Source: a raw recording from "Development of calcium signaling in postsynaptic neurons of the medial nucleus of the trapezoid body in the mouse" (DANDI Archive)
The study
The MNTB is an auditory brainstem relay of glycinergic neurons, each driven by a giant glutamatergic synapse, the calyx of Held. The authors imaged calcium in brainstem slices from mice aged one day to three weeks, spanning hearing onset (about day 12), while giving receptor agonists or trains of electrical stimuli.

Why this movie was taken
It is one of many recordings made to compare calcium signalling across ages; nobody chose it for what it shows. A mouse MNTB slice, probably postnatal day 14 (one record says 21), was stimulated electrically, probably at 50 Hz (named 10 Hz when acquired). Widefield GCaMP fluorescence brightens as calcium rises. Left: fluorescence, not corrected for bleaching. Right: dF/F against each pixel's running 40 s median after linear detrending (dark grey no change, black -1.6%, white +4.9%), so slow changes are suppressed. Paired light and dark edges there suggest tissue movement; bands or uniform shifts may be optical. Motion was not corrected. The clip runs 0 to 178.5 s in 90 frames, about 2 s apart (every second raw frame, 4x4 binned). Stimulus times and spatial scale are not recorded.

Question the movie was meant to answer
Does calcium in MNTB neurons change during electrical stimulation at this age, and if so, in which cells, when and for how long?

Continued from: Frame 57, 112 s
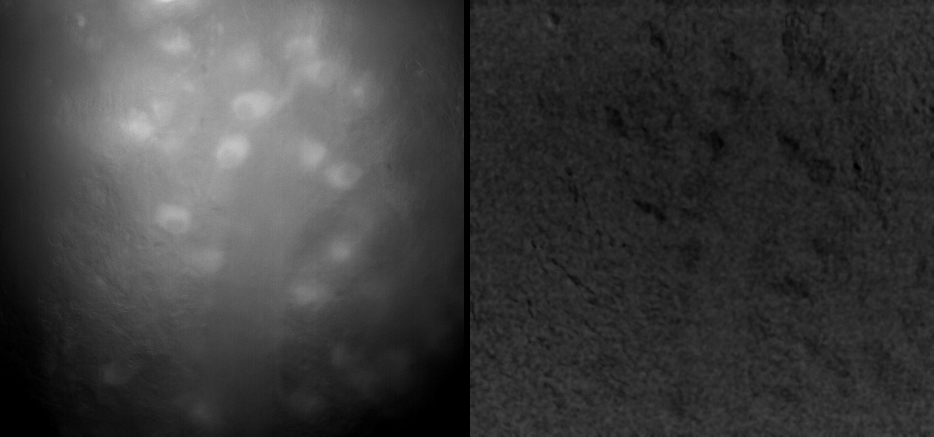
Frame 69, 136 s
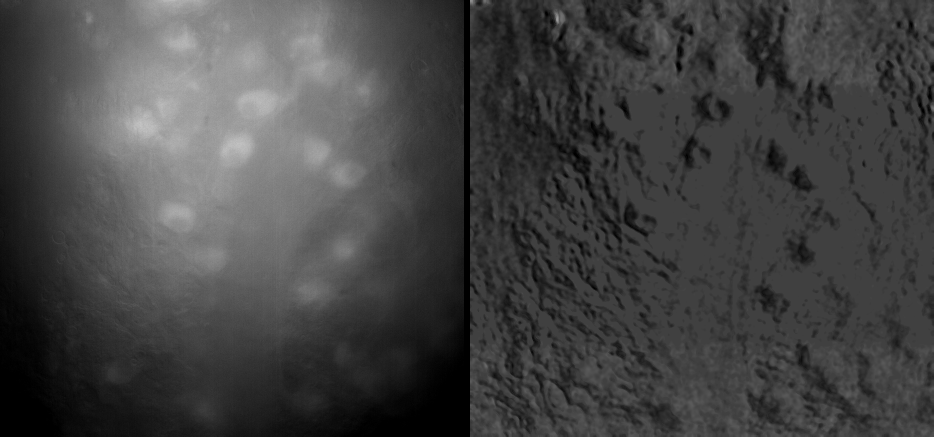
The MNTB neurons still show no clear calcium response; they are displaced again after a quieter interval. From 112 to 124 s the dark flanks on their somata soften with little change of position, and at 128 s only thin light arcs remain on a few cells. Between 128 and 136 s the somata shift in raw fluorescence without clearly brightening, while dark rings, flank patches and fibre edges appear together by 132 s and persist. Calcium changes would not move cells and fibres alike.

Several blurred somata darken almost throughout, and two ring-shaped neurons darken around a lighter centre. Lower cytoplasmic calcium could contribute, but displacement with refocusing is likelier. The smooth no-change tissue between them is not evidence of rest: a steady drift or lasting step can place a pixel exactly at its running median, which may also hide the light partners.

One compact spot at a small outer structure brightens by 128 s and weakens by 136 s; local calcium entry is possible, but the dark edge beside it favours movement.

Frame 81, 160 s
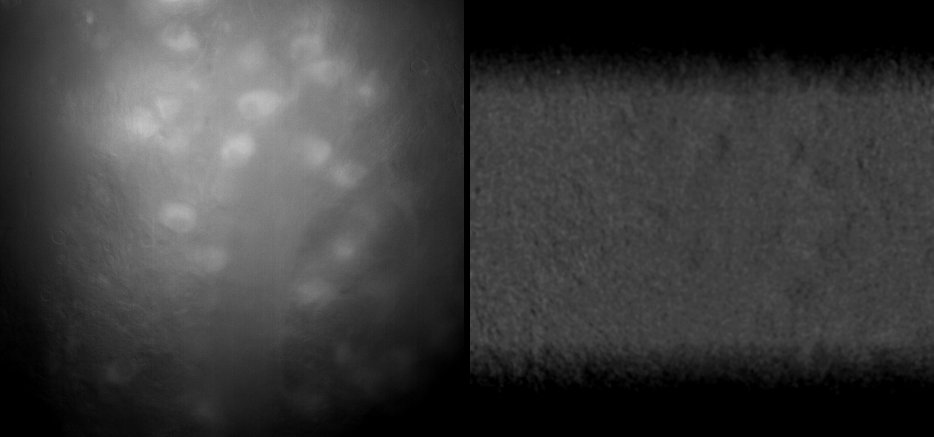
The MNTB neurons still show no clear calcium response; the displacement signal from 128-136 s fades. Dark flank patches on somata and dark fibre edges hold to 140 s, weaken together by 144 s and are nearly gone at 148 s. Recovering cytoplasmic calcium would not erase fibre edges too. The somata keep similar raw brightness while the return that began at 126 s tails off: they creep on by about 5% of a soma width to 150 s, then part of the way back by 160 s, while the running median catches up.

One compact bright body within a blurred cell near the group's edge does change: it gains steadily on its surroundings after about 130 s, its centre by over 3% at 156 s. The tissue just around it dims slightly, so its total signal barely rises. That favours a structure sharpening as the focal plane shifts over calcium entry, which should add light.

At 148-152 s a few somata carry pale arcs, and one blurred neuron a faint light ring; they lie opposite fading dark patches and fibre texture lightens too, so residual movement is likelier. By 156 s cells and neuropil are indistinguishable in dF/F: no train response is evident there, though a slow one could be absorbed. At 160 s the outer tissue drops below range, optically, hiding its cells.

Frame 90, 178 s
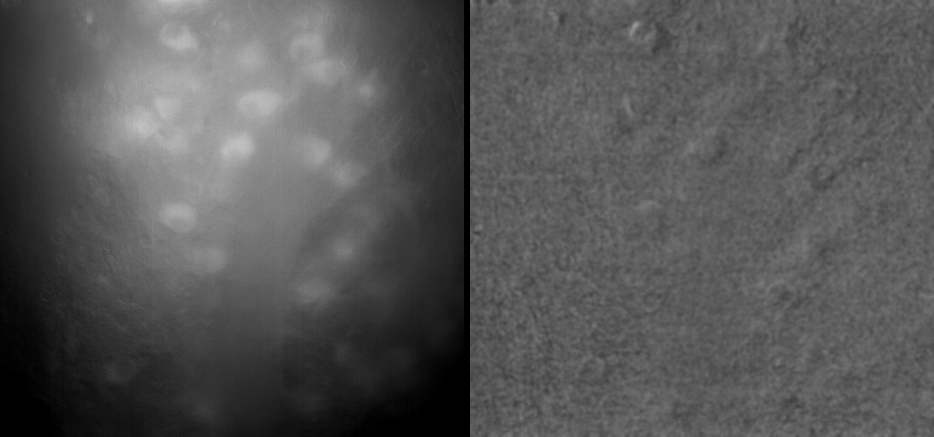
The MNTB neurons end the recording without a clear calcium response, and the slice is almost still, drifting by only about 1% of a soma width. Somata and neuropil are nearly uniform at 164 s; by 166-168 s dark patches mark the flanks of several cells, and one neuron gains a dark ring. Between 168 and 172 s cells and neuropil lighten together, probably optically.

One soma near the field edge then develops a light, nearly complete ring that strengthens to 178 s, while two others show faint light patches at the end. With so little sideways movement, the ring is best read as this cell coming into focus: in raw fluorescence a dim nucleus and bright cytoplasmic rim emerge where a blurred soma stood, while the soma as a whole gains little. Cytoplasmic calcium could still add a small part. Another neuron's ring stays dark. A diffuse light streak along the fibres could include neuropil calcium, but is equally ambiguous.

Across the movie, no group of somata shows a response separable from movement, focus and optical changes. Without stimulus times, this neither shows that the neurons failed to respond nor excludes small or slow calcium rises.

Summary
Each MNTB principal neuron normally receives one calyx of Held, whose glutamate drives firing. Calcium entering through glutamate receptors and voltage-gated channels is removed by buffers, pumps, exchangers and mitochondria; the calcium pump PMCA2 is present in these somata (PMC5304411). GCaMP reports mainly sustained rises. About fifteen to twenty somata were visible, several with bright cytoplasm around a dim nucleus.

One blurred soma began about 5% brighter than its surroundings and faded smoothly into them by about 28 s, halving roughly every 8 s without spreading. Falling calcium or loss of indicator fits this better than refocusing. The slice drifted slowly until about 40 s, stepped at 48-54 s, reversed to 66 s, came back by 86 s, travelled about a fifth of a soma width by 112 s, returned between 126 and 150 s, and was almost still from 160 s. Somata and fibres shifted together, and crescents often swapped flanks. Broad dF/F bands crossed cell boundaries and were optical. Slower field-wide changes, including a 2.5% rise from 82 to 94 s, affected somata and neuropil in proportion to their brightness. By 178 s some ring-shaped neurons had blurred while another soma and a small bright body had sharpened, so the focal plane had probably changed. No shared somatic calcium response emerged.

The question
The movie does not answer the question. No fresh onset in any soma can be separated from movement, focus or optical change, so responding cells, onset and duration cannot be given. After alignment, eight central somata show no rise above about 0.4% of local fluorescence over some 8 s, roughly a twentieth of each cell's brightness above its surroundings; smaller, slower or briefer responses remain possible. The one cell with a probable calcium change was already bright at 0 s, so its onset is unknown. The rise at 82-94 s spares no tissue and leaves soma contrast almost unchanged, which argues against a somatic response. In another recording from the same mouse, analysed the same way, single somata brightened and dimmed by several percent independently of their neighbours, so changes confined to cells can be seen in this preparation. Without stimulus times, and with samples 2 s apart, response failure cannot be claimed.

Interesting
1. The dim soma's early decay could mean that its calcium was elevated before recording, spontaneously or after earlier stimulation, and took tens of seconds to clear. Confidence is moderate that the change is real in that cell, because it kept its width and no neighbour faded nearly as much; loss of GCaMP from a damaged cell is the main rival. Longer baselines, a calcium-insensitive reference dye, a dead-cell stain, and blockers of spikes and glutamate receptors would test this.

2. Some neurons show a clear dim nucleus while others look filled. In acute neonatal cortical slices, GCaMP-filled neurons became more numerous with injury and did not join stimulus-evoked activity (PMC11232372), so filled cells here might be poor responders. Confidence is low, as focus alone could explain the difference. Confocal stacks with a nuclear stain, then calcium responses compared by nuclear filling, would separate these.

3. The slice moves in reversible episodes, and slow field-wide brightness changes coincide with some of them. Perfusion or mechanical drift is likeliest, but activity-related tissue swelling could contribute; I am sure of the movement, not its cause. Registering frames against logged stimulus, lamp and pump times, with and without tetrodotoxin, would test it.

